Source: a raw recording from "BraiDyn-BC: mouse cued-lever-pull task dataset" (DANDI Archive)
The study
Water-restricted, head-fixed mice learned over 15 sessions to pull a lever with the right forelimb within 1 s of a tone, for water, while the dorsal cortex was imaged. Mice were also imaged at rest and, after training, anaesthetised with sensory stimuli.

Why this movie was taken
One of many sessions collected to relate cortex-wide activity to movement and learning; this excerpt was not chosen for its content. Awake female VG1-GC#52 (VGluT1-Cre::Ai162, 110 days), training day 2; 11 of 294 trials rewarded. Wide-field imaging through intact skull; GCaMP6s in excitatory neurons reports population calcium, not single cells. Olfactory bulbs top, visual cortex bottom, left hemisphere left. Left panel: blue-excited fluorescence, fixed contrast. Right: blue minus violet dF/F, against each pixel's 25th percentile in this clip, -5.6% (black) to +24.6% (white); brighter means more active, and some blood-flow signal may remain on vessels. 199 frames, 0 to 59.4 s, about 0.3 s apart, each averaging 9 raw frames, so faster changes blur. Motion-corrected by the authors; no bleaching correction. Scale not recorded. Tones (0.2 s) at 3.9, 9.5, 14.7, 20.0, 25.2, 30.7, 35.9, 41.4, 47.3, 52.8, 58.5 s, all missed, no water; no pulls or licks detected. Load-sensor body movement (session average 1) ranged from 0.4 to 1.6 in 2 s bins, 1.2 to 1.6 at 26-32 s and 1.3 to 1.5 at 36-40 s.

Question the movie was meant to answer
Where and when does cortical activity change, if at all, and is it related to the tones or to body movement?

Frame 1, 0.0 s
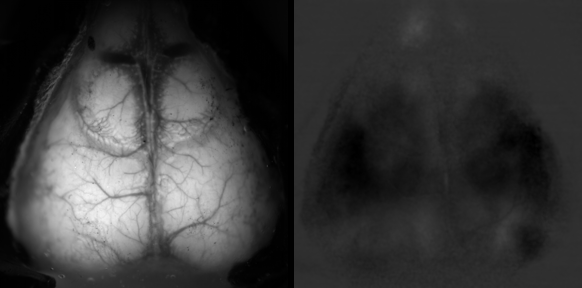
The excitatory neurons of the mouse's dorsal cortex are being read out as a population: VGluT1-expressing cells carry GCaMP6s, which brightens when spiking and synaptic input let calcium in, and decays over roughly a second. Through the intact skull we see the olfactory bulbs in front, then motor areas, somatosensory cortex laterally, retrosplenial cortex along the midline and visual cortex behind. Auditory cortex sits at or beyond the lateral edge, so a tone response there could be missed. Callosal, thalamic and neuromodulatory inputs link these areas, and in other awake mice even small movements and arousal shifts drive much of the cortex together. On day 2 the tone probably means little to this animal, so the test is whether activity follows the tones or the body.

Right now, before the first tone, the cortex is in a low-activity state. Calcium lies below each pixel's own 25th percentile across lateral, probably somatosensory, cortex in both hemispheres, whereas medial posterior cortex is near reference. The roughly bilateral pattern suggests a shared state rather than a local event. A small posterolateral patch on the right is also low, beside a slightly higher strip. Only the left olfactory bulb is clearly raised, perhaps through sniffing, though one frame cannot establish that.

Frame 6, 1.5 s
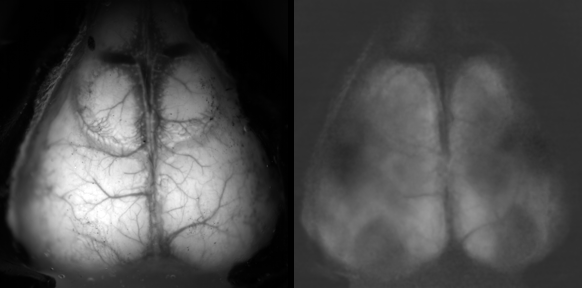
The cortex produces two separate bilateral bursts of excitatory activity within 1.5 s, both before the first tone, so the tone cannot be driving them. The first, at 0.3 s, raises calcium along the midline from medial frontal to retrosplenial cortex and across visual cortex, while lateral, probably somatosensory, areas stay low. It fades by 0.9 s. Visual cortex then drops well below reference on both sides, deepest at 1.2 s, just as small anterolateral frontal patches, probably motor cortex, begin to rise. By 1.5 s activity spans frontal, medial and posterior cortex, but primary visual cortex lags behind its surround.

The mirrored, area-specific pattern argues against lamp flicker and fits shared input from callosal, thalamic or neuromodulatory pathways. The frontal lead could reflect a small movement, but total body movement averaged only 0.7 of the session mean over these 2 s, so no large movement is needed. The opening low state was therefore a brief trough, not a sustained quiet period.

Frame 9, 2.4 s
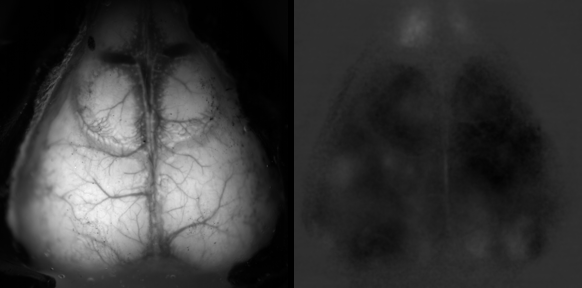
The cortex ends its second burst with a widespread loss of excitatory activity, still well before the first tone at 3.9 s. The decline is stepwise: by 1.8 s lateral and frontal areas are fading while strips beside the midline hold on, then between 1.8 and 2.1 s calcium collapses almost everywhere. Primary visual cortex, which never caught up with its surround, is among the lowest areas at 2.1 s. By 2.4 s the trough is deepest across right frontal and somatosensory cortex, while right visual cortex is already partly recovering and small left parietal and lateral patches stay higher. The hemispheres are thus only loosely matched.

Shared excitatory drive has probably been withdrawn, perhaps with added inhibition. Residual blood-volume signal could deepen the dip.

The olfactory bulbs do the opposite, rising by 1.8 s and staying raised. The left looks stronger partly because the right bulb is dimmer and its change is damped here; at 1.8 s the two rose almost equally in the fluorescence itself. Their mitral and tufted cells may be following sniffing, but breathing is not shown. This opposition argues against a lamp change.

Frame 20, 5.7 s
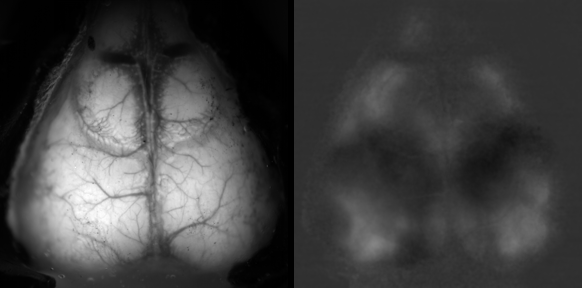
The cortex moves from a shared rise to a seesaw between somatosensory and visual areas, and the tone does not start it. Medial and posterior cortex recover first, by 3.0 s, while right somatosensory cortex stays low. Visual and retrosplenial calcium peaks at 3.3 s; by 3.6 s visual cortex is already falling as the limb or trunk areas rise, so nearly all dorsal cortex is briefly above reference. The visual fall thus begins before the 3.9 s tone and is below reference on both sides in the frame that contains it.

By 4.2 s anterolateral strips and paired patches, probably limb or trunk somatosensory cortex, stand out. The patches peak near 4.5 s and fade by 5.1 s, when posterior cortex is deepest. By 5.7 s the pattern has reversed: lateral visual and anterolateral frontal cortex are raised and somatosensory cortex is low.

The patches could still include a tone-evoked startle or sensory feedback from a small movement, but they were already rising before the tone and total body movement was only 0.9 of the session mean. The olfactory bulbs stay raised until 5.1 s, then fade, independently of cortex.

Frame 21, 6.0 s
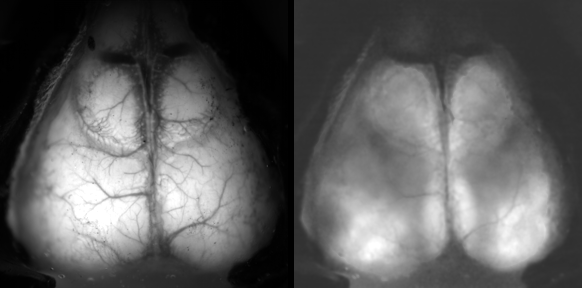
Excitatory neurons across nearly the whole dorsal cortex become active together within one 0.3 s step, the strongest rise so far. Visual cortex, already raised laterally at 5.7 s, climbs highest on both sides, to about 21% above reference. Retrosplenial cortex joins as paired strips beside the midline, and frontal activity spreads from its anterolateral edges to the medial motor areas. Somatosensory cortex, the trough of the seesaw, is also carried above reference but lags, so the earlier regional pattern still shapes the response.

Such a fast, bilateral rise probably reflects shared thalamic, callosal or neuromodulatory drive, perhaps an arousal shift. Body movement was slightly below average before it (0.9) and lower in the 2 s that begin with it (0.6), so a body movement large enough to explain it is unlikely, though face and eye movements are not measured. It comes about 2 s after the tone, too late for a simple sensory response. The olfactory bulbs do not change with the burst, which argues against a general lamp change; the faint glow along the left skull margin is probably scattered light.

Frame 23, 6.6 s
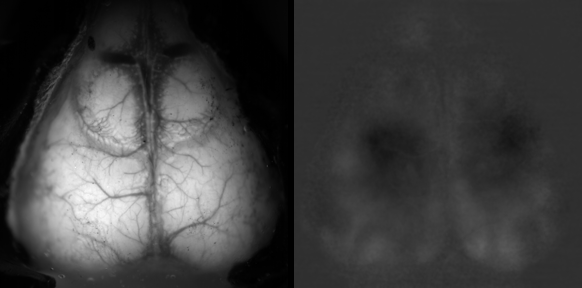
The excitatory population ends its synchronous burst almost as abruptly as it began. Calcium falls by about half across frontal, retrosplenial and visual cortex by 6.3 s and is near reference almost everywhere by 6.6 s. A drop at least as fast as GCaMP6s normally decays implies that firing was nearly shut off, probably through withdrawn shared drive plus recruited inhibition, which is not labelled here. The uncorrected fluorescence fell just as steeply, so the blood-flow subtraction did not create the collapse.

The regional order survives the collapse. Somatosensory cortex, which lagged during the rise, falls below reference first and ends as paired troughs, broader on the left, probably over limb areas. Visual and right retrosplenial cortex, the most active at the peak, keep only a faint residue. The burst therefore seems to have been added to the existing visual–somatosensory seesaw rather than resetting it.

No tone falls in this interval, and body movement averaged only 0.6 of the session mean. The olfactory bulbs do not rise this time; they sink slightly, so a cortical collapse is not always accompanied by a bulb rise.

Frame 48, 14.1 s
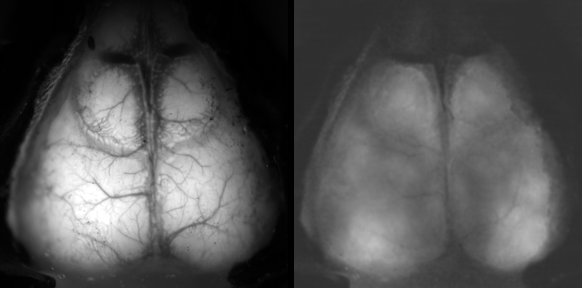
The excitatory network keeps alternating between regional patterns and cortex-wide activation, and the tone does not set the timing. By 7.8 s visual cortex is strongly active, especially on the right, while motor and anterior somatosensory cortex are below reference. Medial frontal and retrosplenial cortex rise by 9.0 s and surge at 9.3 s, when retrosplenial cortex reaches about 15%, among its strongest activations so far. That rise precedes the 9.5 s tone, and it is already fading by 9.6 s. Visual and frontal activity returns at 10.2–10.5 s, about 1 s after the tone; an evoked part cannot be excluded, but similar rebounds needed no tone.

Left posterior cortex is low by 11.7 s and most areas are near reference at 12.9 s. Then nearly all dorsal cortex is active at 14.1 s, highest in visual and frontal areas, 0.6 s before the next tone.

Body movement was at its lowest, 0.4 of the session mean, from 8 to 12 s, yet the retrosplenial surge happened then. The paired patches, probably hindlimb or trunk somatosensory cortex, return weakly at 7.8 s and again at 11.7–12.9 s, during and just after this stillness. Spontaneous bilateral coupling therefore explains them better than startle or bodily feedback.

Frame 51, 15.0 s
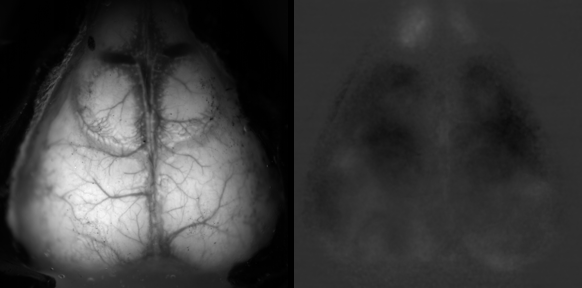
The cortex completes another synchronous excitatory burst and then shuts it off, with the tone falling during the collapse rather than before the rise. Calcium keeps climbing to a 14.4 s peak, highest in visual cortex on both sides, so the burst cannot be tone-evoked. By 14.7 s, about tone onset, activity has already dropped steeply almost everywhere, and a left posterolateral area is among the first to go low. By 15.0 s somatosensory and anterior frontal cortex are below reference, deepest laterally on the right, while visual cortex is near reference.

The tone could have hastened the last step, but the tone-free collapse at 6.3–6.6 s was just as abrupt and also left somatosensory troughs. Intrinsic termination, probably lost shared drive plus inhibition, is therefore sufficient, though residual blood signal may depress the troughs further.

The olfactory bulbs start to rise with the burst, at 14.1–14.4 s, and reach their plateau as cortex falls, so they follow the burst rather than simply opposing it. No such rise followed the burst at 6.0 s. Sniffing or a small movement is possible; body movement was 0.9 here, breathing is not measured.

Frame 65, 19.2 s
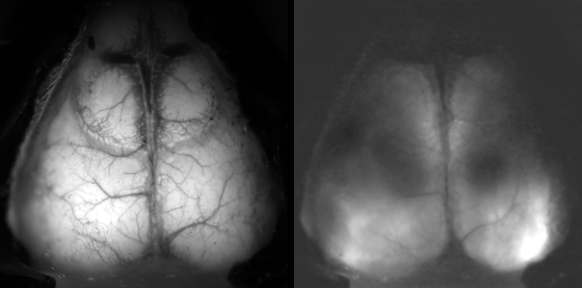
The excitatory network cycles through regional patterns after the tone, then builds another strong posterior activation before the next one. By 15.6 s, 0.9 s after the tone, anterolateral frontal cortex, probably motor areas, is raised on both sides while visual cortex is deeply low. A tone- or movement-related contribution is possible, but a weaker version of this frontal–visual opposition preceded any tone at 1.2 s. The paired hindlimb or trunk somatosensory patches switch from low to raised by 16.2 s.

Visual cortex then briefly splits between hemispheres: left is active and right low at 17.1 s, before both are high at 17.7 s. Local or thalamic drive can therefore separate the two sides; in rodents, callosal terminals are concentrated in a narrow strip at the border of primary visual cortex [PMC3388387]. By 18.6 s activity has moved to medial frontal and retrosplenial cortex, with paired visual dips. Visual cortex rebounds strongly by 19.2 s, brightest laterally on the right, 0.8 s before the next tone. Body movement was 0.6 of the session mean at 16–18 s and 0.9 at 18–20 s, so no large movement accompanies these changes.

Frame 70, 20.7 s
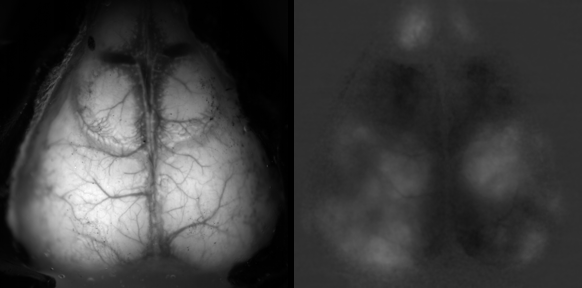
The excitatory network passes activity from visual to frontal to somatosensory cortex, and this sequence starts before the 20.0 s tone. By 19.5 s motor areas on both sides have joined the posterior activation, and even the somatosensory troughs have been lifted above reference. By 19.8 s frontal and visual calcium is falling while the probable limb or trunk patches peak near 12% and overtake their surround. They stand out most at 20.1 s, broader on the right, so the tone cannot have started their rise, though it might have prolonged it.

Frontal cortex drops to or below reference by 20.4 s, followed by midline and right medial visual cortex at 20.7 s; the patches and left visual cortex fade more slowly. A late wave of bodily feedback or local recurrent firing could explain this, but body movement was only 0.9–1.0 of the session mean, so a large movement is not needed for strong limb or trunk activity. Somatosensory cortex therefore does not always go low first when a burst ends, as the earlier collapses suggested.

The olfactory bulbs rise from 19.5 s, during the burst, and peak at 20.7 s as cortex falls, as around 14.4–15.0 s.

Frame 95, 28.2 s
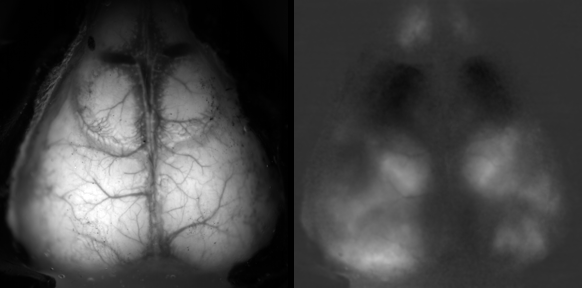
The excitatory network rebuilds its posterior-to-frontal activation, then switches to a somatosensory pattern as body movement rises. Visual and retrosplenial cortex are active by 21.9 s, lateral visual cortex is intense by 23.1 s, and by 24.6 s frontal areas have joined around weakly active somatosensory islands. These islands reach about 7% at 24.9 s, before the 25.2 s tone and with movement still low (0.7), then fade.

By 25.8 s visual cortex has dropped, far more deeply on the right, while frontal cortex is raised. The visual fall began after 24.6 s; those around 3.9 and 14.7 s also began before the tone, so a tone is not needed.

From 26.4 s the probable limb or trunk patches are strongly active, reaching 13–14% by 26.7–27.3 s, and they persist at 28.2 s as frontal cortex sinks on both sides. Movement averages 1.6 from 26 s, which fits bodily feedback; paw areas brighten during locomotion in other mice [PMC10592480]. Two-second bins cannot establish order. The olfactory bulbs rise from 25.8 s, while frontal cortex is still active, to their strongest level so far at 27.6 s, and decline as frontal cortex sinks. They thus go with the movement bout rather than with a low cortex.

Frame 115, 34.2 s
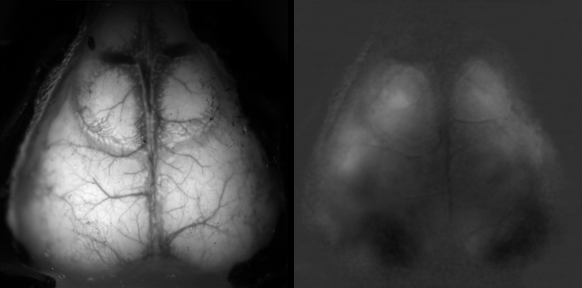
The cortex holds a somatosensory–visual pattern through the period of raised movement, then lets it go soon after. The paired limb or trunk patches stay active from 28.2 to about 32.4 s, close to the 26–32 s movement window, which strengthens the case for bodily feedback. Visual cortex surges on both sides at 29.1–29.7 s, above 20% on the left, perhaps through the movement-linked gain known in other mice, while frontal cortex stays low. Visual cortex surges again at 33.0 s, right more than left, when the patches have faded to near reference, so the two areas can be driven separately. A broad activation follows at 33.3 s.

The patches dim by 30.3 s and strengthen again through 31.2 s, 0.5 s after the tone. A tone contribution is possible, but they were already active and movement was high.

By 34.2 s visual cortex is below reference on both sides while frontal and left lateral, perhaps face, somatosensory cortex are raised. This opposition comes 3.5 s after the tone, so similar earlier visual dips need no tone. The olfactory bulbs fade by 30.3 s although movement still averages 1.2, so they do not simply track its size.

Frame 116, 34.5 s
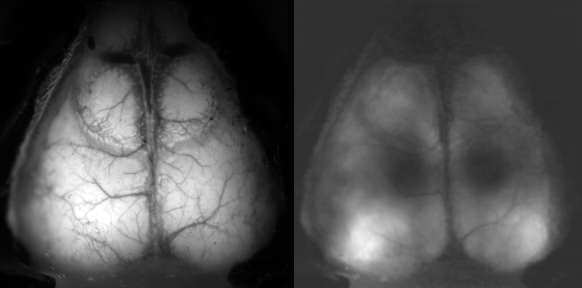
Excitatory neurons in visual cortex swing from below reference to strong activity on both sides within one 0.3 s step, highest in left posterolateral cortex, which reaches about 20%. Retrosplenial cortex and the medial frontal strip rise with them. The two frontal peaks and the left lateral, perhaps face, patch gain little or nothing: their hot spots flatten as their surround rises. The paired limb or trunk areas are left as islands near reference, so this drive largely bypasses them.

Visual dips were also followed by rebounds at 5.1–6.0 and 18.6–19.2 s, so trough then surge looks like a recurring motif. Release from inhibition, or thalamic rebound firing, could produce it, but neither is measured here.

The surge comes 3.8 s after the last tone and 1.4 s before the next, so a simple tone response is unlikely. Body movement averaged only 0.6 of the session mean from 34 to 36 s, so a body movement is unlikely too; an arousal shift or an eye or face movement remains possible. The olfactory bulbs stay near reference, which argues against a lamp change.

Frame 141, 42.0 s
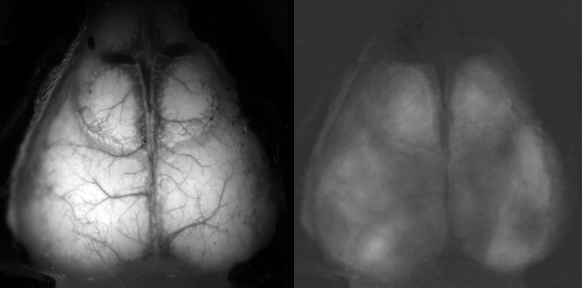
The excitatory network repeats the sequence seen around the earlier movement bout, frontal activity with a visual trough and then somatosensory activity, but this time visual cortex stays almost silent. By 35.7 s visual cortex is low, more so on the right, while frontal and anterolateral areas are raised, too early for the 35.9 s tone to explain. Frontal activity collapses by 36.6 s and fires again, strongly, at 36.9 s, 1 s after the tone and inside the movement bout, so either could contribute. The limb or trunk patches, already rising on the right at 35.7 s, flare briefly at 36.0 s, are weak at 36.6–36.9 s and dominate from 38.1 to 39.6 s.

Most patch activity falls within the 36–40 s movement window and is gone by 40.5 s, supporting bodily feedback. It is weaker than in the first bout, about 5% against 11%, although movement is nearly as high. Visual cortex hovers within about 3% of reference throughout, whereas it surged above 20% in the first bout, so movement alone does not set visual gain. The two bouts probably involved different movements.

By 40.8 s medial frontal, retrosplenial and posterior cortex have reactivated, before the 41.4 s tone. At 42.0 s right lateral cortex has switched to raised. A tone contribution there, perhaps at the auditory edge, cannot be excluded, but this is one trial within an ongoing rise.

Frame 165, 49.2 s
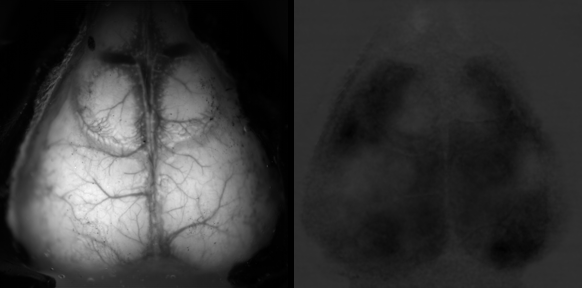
The excitatory network drives visual cortex to its strongest activation so far, in repeated surges, then falls into a widespread low state. Frontal cortex leads at 43.2 s. Visual cortex then jumps to about 24% on both sides at 43.8–44.1 s, reaching the display ceiling on the right, while anterolateral frontal cortex sinks to or below reference. Visual activity drops to 2–3% by 45.0 s as frontal areas recover, surges again to about 19% at 45.3 s, and retrosplenial cortex peaks just after, at 45.6 s, 1.7 s before the 47.3 s tone. The limb or trunk areas take part at first, at 7–10% until 44.7 s, but drop behind in the second surge and are below reference by 46.5–47.1 s as visual cortex regrows. So this drive recruits them only sometimes.

Body movement averaged only 0.7 from 40 to 48 s, so these surges need no large movement. Visual activity rises once more before the 47.3 s tone, dips at 47.7 s and peaks at 48.3 s, 1 s after it; a tone contribution is possible, but the same recurrence preceded it. By 49.2 s most cortex is below reference, deepest in anterolateral frontal and right visual areas, while left parietal cortex is relatively spared. Shared drive has probably been withdrawn, as at 2.4 s.

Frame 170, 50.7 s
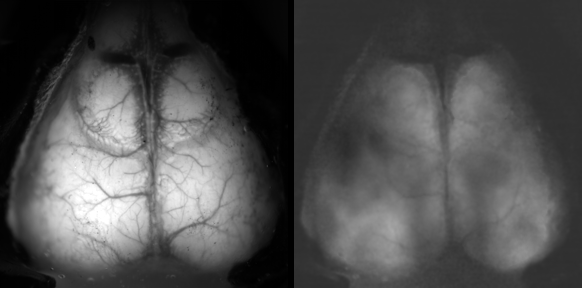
The excitatory network stays mostly silent for over a second, then reactivates almost everywhere within one 0.3 s step. The low state is not uniform: retrosplenial strips rise briefly at 49.5 s while right visual cortex sinks further and anterolateral cortex stays low, and lateral visual cortex flickers up on both sides at 50.1 s. Visual activity then fades and anterolateral frontal cortex edges up at 50.4 s. These weak, bilateral events probably reflect local or thalamic drive too small to recruit the rest of cortex.

By 50.7 s visual and medial frontal areas lead a broad burst, while left anterolateral, perhaps face, somatosensory cortex stays low and the right limb or trunk area lags. The burst resembles that at 6.0 s, so shared arousal-linked drive is again likely. It comes 3.4 s after the last tone and 2.1 s before the next, arguing against a simple tone response. Body movement was 1.0 of the session mean from 50 to 52 s, average rather than raised, so a small movement could accompany it. The olfactory bulbs are near reference as cortex rises.

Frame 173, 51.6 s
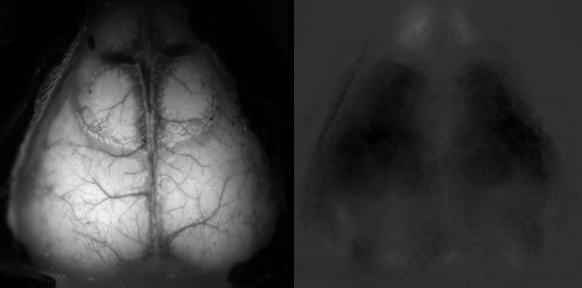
The excitatory network ends its broad burst within about 0.6 s and drops into one of its deepest frontal–somatosensory troughs, with no tone in the interval. Calcium peaks at 51.0 s, highest in visual cortex on both sides, while left anterolateral somatosensory cortex still lags. Activity has more than halved almost everywhere by 51.3 s, and that lagging area is among the first below reference. By 51.6 s frontal and lateral somatosensory cortex are very low on both sides, whereas visual cortex and the midline strip stay nearer reference.

Frontal cortex was strongly active at the peak, so its trough is not just a failure to join the burst. Loss of shared drive plus recruited inhibition probably silenced its ongoing firing. The uncorrected fluorescence falls just as fast, so the blood-flow subtraction did not create the collapse.

The olfactory bulbs start to brighten at 51.0 s, at the burst peak, and rise further as cortex collapses, about equally on the two sides in the fluorescence itself. The same burst-then-bulb sequence occurred around 14.4 and 19.5 s. Body movement was close to average each time (0.9–1.0), so a small movement or sniffing may accompany these bursts, but breathing is not measured.

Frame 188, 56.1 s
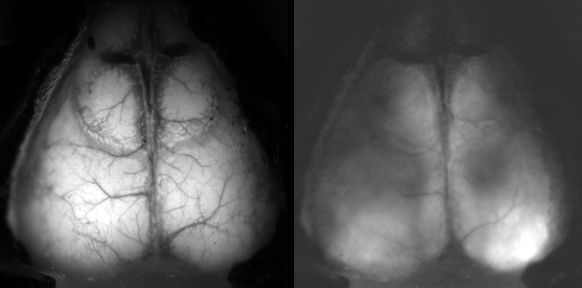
The excitatory network sinks into its deepest widespread trough, then rebuilds from visual cortex through the midline to another strong posterior burst. By 52.2 s the collapse has engulfed most of visual cortex too, so the trough seen at 51.6 s was still developing; much of cortex stays at the display floor until 52.5 s, so its true depth is unknown. Lost shared drive plus inhibition is probable. The olfactory bulbs fade while cortex is still at the floor, so they do not wait for its recovery.

Visual cortex then jumps from trough to about 12% in the single frame that opens with the 52.8 s tone, is already weaker at 53.1 s and is low again by 53.7 s. This is the closest tone coincidence so far, but similar one-step surges occurred without a tone at 6.0 and 34.5 s, and visual cortex did not jump at the other tones. The paired limb or trunk areas stay behind, still strongly low at 53.7–54.0 s, again bypassed by this drive.

Frontal and retrosplenial activity builds by 54.3 s while visual cortex dips at 54.6–54.9 s. Its right side recovers first by 55.2 s, reversing the hemispheric split at 17.1 s. By 56.1 s right lateral visual cortex is intense, repeating the dip-then-surge motif, and the limb or trunk areas rise modestly. Body movement was low, 0.7 then 0.5, from 52 to 56 s.

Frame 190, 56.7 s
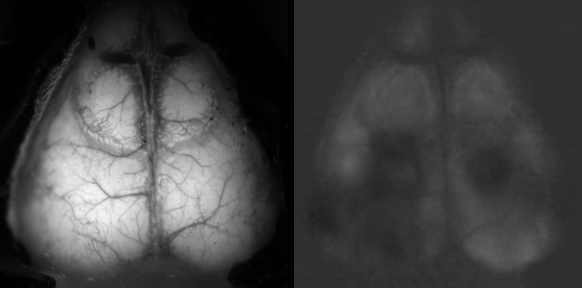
The excitatory network shuts off its posterior burst within 0.6 s while activity shifts to anterolateral cortex, about 4 s after the last tone and 1.8 s before the next. Calcium falls first across visual, retrosplenial and medial frontal cortex by 56.4 s. By 56.7 s left visual cortex is near reference, but right visual cortex, the most active at the peak, keeps a weak residue. The probable limb or trunk areas, which joined the burst only weakly, end near reference, lower than their surround.

The collapse is not uniform: between 56.4 and 56.7 s anterolateral frontal areas rise on both sides, as does the left lateral, perhaps face, somatosensory patch, with a fainter right counterpart. The pattern resembles that at 34.2 s, so shared drive has probably been withdrawn from posterior cortex as orofacial or whisker-related circuits engage. A small face movement is possible, but none is measured here; total body movement was 1.0 of the session mean.

The olfactory bulbs are slightly raised although frontal cortex is not low, which weakens the link between bulb rises and frontal-low states.

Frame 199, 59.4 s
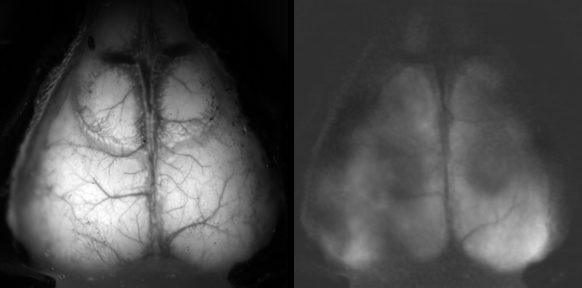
The excitatory network repeats its visual dip-then-surge, then hands activity from anterolateral to medial cortex. Visual cortex falls to the display floor on both sides at 57.6 s while anterolateral frontal cortex climbs steadily. By 58.2 s both regions are strongly active together, so their opposition is not obligatory; the limb or trunk areas between them stay low. This precedes the 58.5 s tone, which therefore did not start it. Anterolateral activity peaks at 58.2–58.5 s, 13–14% on the left, its strongest in the clip, with body movement only 0.5 of the session mean. In other mice anterolateral frontal cortex fluctuates most, and symmetrically, at rest [PMC10592480].

Visual activity is already fading at 58.5 s and is near reference in most parts by 58.8 s, whereas the anterolateral strips, probably motor and orofacial circuits, last longer. By 59.4 s they are back near reference and medial frontal, retrosplenial and visual cortex are raised, most strongly right lateral visual cortex. The tone may have contributed to this switch, but similar rises needed none.

Across the clip, shared spontaneous drive probably dominates: no robust tone-locked response emerges, and the clearest movement link is limb or trunk activity during the two bouts of raised movement.

